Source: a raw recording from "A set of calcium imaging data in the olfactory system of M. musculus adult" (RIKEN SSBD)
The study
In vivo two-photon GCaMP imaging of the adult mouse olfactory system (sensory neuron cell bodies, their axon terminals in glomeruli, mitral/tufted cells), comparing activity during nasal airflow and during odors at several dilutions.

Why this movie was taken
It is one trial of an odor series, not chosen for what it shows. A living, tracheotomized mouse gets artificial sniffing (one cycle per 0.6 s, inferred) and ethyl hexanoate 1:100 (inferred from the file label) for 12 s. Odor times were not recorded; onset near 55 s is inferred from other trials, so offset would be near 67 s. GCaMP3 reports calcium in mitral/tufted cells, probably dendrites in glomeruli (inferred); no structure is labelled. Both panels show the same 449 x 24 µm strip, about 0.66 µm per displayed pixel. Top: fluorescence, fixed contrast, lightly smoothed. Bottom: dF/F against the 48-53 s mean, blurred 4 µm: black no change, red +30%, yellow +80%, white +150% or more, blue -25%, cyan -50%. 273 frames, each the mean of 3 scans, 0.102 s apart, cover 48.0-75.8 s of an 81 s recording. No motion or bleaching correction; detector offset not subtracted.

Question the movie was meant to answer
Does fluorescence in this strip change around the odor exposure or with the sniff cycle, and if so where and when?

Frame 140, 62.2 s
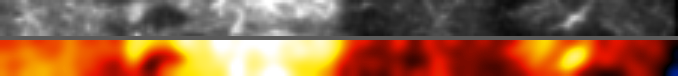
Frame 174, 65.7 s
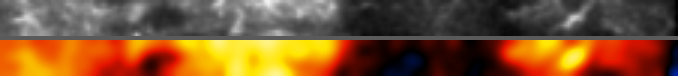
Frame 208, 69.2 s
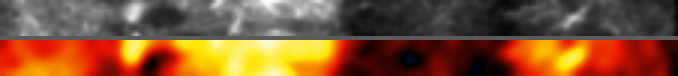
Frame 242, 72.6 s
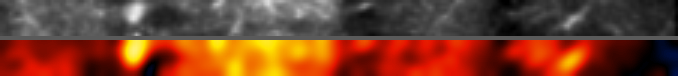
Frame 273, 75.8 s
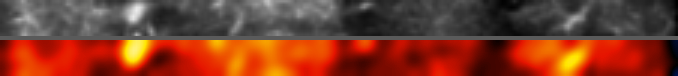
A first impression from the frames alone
Calcium surges in one territory as its sniff ripple collapses, about 12 s after response onset. Seen: the expected sniff low at 67.2-67.4 s does not come. Calcium climbs to nearly 120% by 67.7 s while the ripple falls from about 30% to 8%. The near end falls and the territory across the edge stays near its mean. Earlier notes report the surge in three repeats. Inference: odor removal may release these dendrites from inhibition that was cutting into each sniff, so loss of the troughs and the higher mean could share one cause. Continued spiking of sensory neurons with an after-response, or a pressure or odor transient at valve closure, could also do this.

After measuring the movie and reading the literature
Calcium jumps about when the odor ends
In one strongly odor-driven patch of one mouse's olfactory bulb, calcium rose about 12 s after its odor response began, at the moment another sniff-linked dip was due, and then fell away over several seconds; this happened in all four repeats, but its cause was not tested.

The cause of this event was not tested: odor duration never varied, there was no blank valve switch, and no sensory terminals or interneurons were imaged. Even the time of odor offset is inferred. All four trials come from one mouse and one field.

The mouse received artificial sniffs every 0.6 s and ethyl hexanoate for 12 s. The strip probably shows mitral and tufted cell dendrites in several glomeruli. One bright territory was strongly excited and, late in the odor, carried a large sniff ripple.

The reported event is real in that territory, in 4 of 4 trials. About 12 s after response onset, calcium rose when a fall was due. Mean level rose by 0.12-0.19 while the ripple dropped to roughly a third. It came 12.02-12.14 s after each trial's own onset and stood 0.22-0.27 above the extrapolated course, against at most 0.09 at sham cut points. It survives in odd and even frames, in both halves of the strip and in the grey panel, so averaging and colour scaling did not create it. The note misplaced the missing low, due near 67.5 s, not 67.2 s. The surge only slightly exceeds the earlier peaks, and in one trial it does not.

Timing suggests an offset response. Before odor, all territories rippled together. During odor the bright territory's ripple shifted by half a cycle, so calcium fell at the phase when odor first drove the strip. The surge came about 20 sniffs after onset, when the first odor-free sniff is expected. The near territory's ripple halved and regained its pre-odor phase at about that time. Steep falls during odor, then decay over 6-9 s, suggest that drive outlasted odor. Release from a suppression tied to each odor sniff would fit, about 50%.

Several results count against that. The right territory also had an inverted ripple but hardly surged, and stayed inverted later in presumed clean air. The bright ripple did not return to its old phase. A column-by-column link between inverted ripple and surge beat shifted maps in only 2 of 4 trials and shrank when response level was controlled, so I dropped it. A published comparison of glutamate input and calcium found suppression mostly in the input, against the first reader's circuit inhibition. Nonlinear after-response, falling residual odor and a valve transient remain possible.

Offset responses in the bulb are known. The nearest paper opened, PMC13066794, images them in the same kind of dendrites. What I did not find in print is a surge coinciding with loss of a half-cycle-shifted sniff ripple in a territory still excited. The likely source paper was unreadable and may plot these traces.

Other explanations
1. Nonlinear or delayed excitation with an after-response (about 20%). FOR: explains the half-cycle shift and the slow decay. AGAINST: with linear excitation that does not grow from sniff to sniff, removing pulses cannot lift the signal above its extrapolated course, yet it is +0.22 to +0.27 above, 4 of 4. Nonlinear versions remain open.
2. Falling residual odor passing through a more effective concentration, with sensory neurons recovering (about 15%; overlaps with release of sensory-neuron silencing). FOR: decay over seconds. Untested: needs input imaging and a dilution series.
3. Valve or pressure transient (about 10%). FOR: ripple in near and end territories is weaker for about 1 s at offset, and end falls in 4 of 4. AGAINST: surge largely confined to one territory; far and end ripple continues. No blank trial.
4. Fixed delay from onset, unrelated to offset (about 4%). FOR: the delay is 12.0-12.1 s in 4 of 4 and duration never varied. AGAINST: near-territory phase reverts at about the same time.
5. Motion, focus, clipping, averaging or display scaling (about 1%): see checks.

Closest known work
NEAREST: PMC13066794 (passages opened). SAME: calcium in mouse mitral/tufted dendrites in glomeruli after odor end; release of odor-evoked inhibition proposed, mechanism left undefined there too. DIFFERS: awake mice, 5 s odors, OFF anticorrelated with ON; here the surge is in a territory still strongly excited. LEFT AS NEW: a mean rise coinciding with loss of a half-cycle-shifted sniff ripple in that territory.
PMC6397952 (passages opened). SAME: a subset of mitral/tufted cells respond to concentration decrements within a sniff. DIFFERS: spikes; no shifted calcium ripple in the passages read.
PMC3578271 (passages opened). SAME: OFF calcium responses, proved by varying duration. DIFFERS: juxtaglomerular cell bodies.
PMC8059884 (passages opened). SAME: sniff-linked dynamics; stronger adaptation at high concentration. DIFFERS: suppression mostly in the input; no offset surge in the passages read.
PMC7198493 (passages opened). SAME: sensory neurons can be silenced by depolarization. DIFFERS: in knockouts lacking OMP; heterozygous cells kept firing, so weak support.
PMC4585128 (not opened; abstract): habituation reflects reduced peripheral input.

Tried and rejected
- Global gain or focus change: rejected; territories change differently.
- Clipping, colour map, frame averaging: rejected.
- Chance in an oscillating trace: rejected by sham cuts.
- Sniff pump stopping: rejected; far and end ripple continues at the sniff period.
- Inverted ripple predicting the surge column by column: rejected as evidence (2 of 4 by shifted maps; shrinks when level is controlled). The across-strip rho of 0.68-0.90 is mostly a contrast between territories, and outside the bright one it fell to 0.25 in one trial.
- Slow bright spot at x 125-142: its timing varies between trials; excluded.
- Sensory-neuron silencing paper: weak support, heterozygous cells kept firing.
- PMC3098702 not open; PMC11908152 no match.

